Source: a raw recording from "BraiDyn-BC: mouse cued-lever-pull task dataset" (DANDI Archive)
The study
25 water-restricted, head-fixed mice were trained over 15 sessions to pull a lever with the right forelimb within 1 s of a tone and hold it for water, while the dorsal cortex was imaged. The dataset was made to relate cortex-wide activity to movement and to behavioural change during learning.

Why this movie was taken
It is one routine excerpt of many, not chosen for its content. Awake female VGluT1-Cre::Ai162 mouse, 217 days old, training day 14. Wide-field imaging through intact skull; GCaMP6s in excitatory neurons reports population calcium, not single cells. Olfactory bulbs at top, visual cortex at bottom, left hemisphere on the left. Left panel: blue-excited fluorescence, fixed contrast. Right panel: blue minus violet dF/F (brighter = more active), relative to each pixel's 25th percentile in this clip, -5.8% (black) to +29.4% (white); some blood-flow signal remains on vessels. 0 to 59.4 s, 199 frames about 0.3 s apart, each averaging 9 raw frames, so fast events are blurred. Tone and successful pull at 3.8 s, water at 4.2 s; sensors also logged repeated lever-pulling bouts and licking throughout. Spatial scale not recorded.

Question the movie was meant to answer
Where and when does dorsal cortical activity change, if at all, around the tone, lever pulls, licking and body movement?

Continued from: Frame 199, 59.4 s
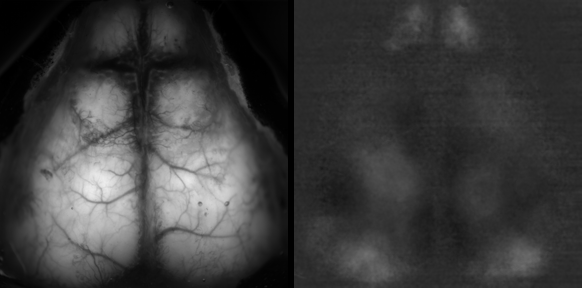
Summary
Excitatory populations of the dorsal cortex switch between broad active states and troughs roughly every 3 to 5 s, and each active state from 4.2 s on matches one of 16 logged lever-pulling bouts, only the first of them cued. Around the tone, pull and water, frontal cortex rises at 3.9 s, lateral margins and central foci join by 4.5 s, and the central foci, probably limb cortex, peak at 6.3 to 6.9 s before collapsing once pulling ends at 6.8 s. Similar sequences recur with uncued pulls, notably at 16.5 to 18.0, 39.0 to 40.2, 49.2 to 50.4 and 52.8 to 54.0 s. At 39.3 to 40.2 and 49.5 to 50.4 s limb cortex holds steady while frontal cortex falls, so the shift is partly persistence, not spread. The order is not fixed: central foci lead at 9.0 s, probable whisker cortex outlasts them at 48.6 s, and left limb cortex reaches the display ceiling at 43.2 and 58.2 s. A frontal-retrosplenial state appears at 12.6, 15.6, 26.4 and 45.9 s. Visual cortex often outlasts frontal cortex, but its level in troughs varies. Olfactory bulb activity peaks as frontal activity wanes.

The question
The movie answers in good part. After the tone, frontal cortex rises by 3.9 s and lateral and central cortex on both sides by 4.5 s, following the low state at 3.6 s. Every later logged pull brings a frontal rise of about 9 to 29%, and three uncued ones (16.5, 39.3, 49.2 s) exceed the rewarded response, so most of that response is not specific to tone or reward. At 39.0 s the frontal surge precedes the logged pull. Lick contacts are logged through several troughs, so licking alone does not set the level. One trial, with tone, lick, pull and water within 0.4 s, cannot separate their contributions. Left dominance (43.2, 58.2 s) is not a dependable sign of the right forelimb: the right focus was stronger during the pulls at 6.6 and 9.6 s, and in other sessions of this mouse and another the left was larger in only about half of pulls. The sinus brightens with pulls, but uncorrected frontal fluorescence rises as much as the corrected signal, so blood-flow correction does not create the largest surges.

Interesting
1. The bulbs are quiet at frontal onsets (16.5, 39.3, 49.2 s) and peak 0.6 to 2.1 s after the frontal peak in all 16 bouts. Breathing may be reorganised around pulling and licking. I am fairly sure of the pattern in this session, but it is weaker in other recordings, and the cause is unknown. Nasal airflow recording and odour control would test it.

2. Probable whisker cortex sinks below baseline beside active limb cortex (24.3, 40.2, 50.4, 59.1 s). This could be local inhibition, lost whisker input or residual blood signal. The recurrence is fairly convincing, the mechanism is not. Whisker video, interneuron imaging and independent haemodynamic measurement could separate these.

3. Frontal and retrosplenial cortex activate together while limb cortex stays low (12.6, 15.6, 26.4, 45.9 s), each time within a second before a logged pull. Other sessions of this mouse show the state before pulls too, but it precedes only a minority of pulls here, and a resting mouse shows it with none nearby, so it is not sufficient for movement. Other work found that cortex-wide activity predicts self-initiated lever pulls seconds ahead (PMC9671502). Aligning many sessions to face video, pupil and lever traces would show what this state contributes.

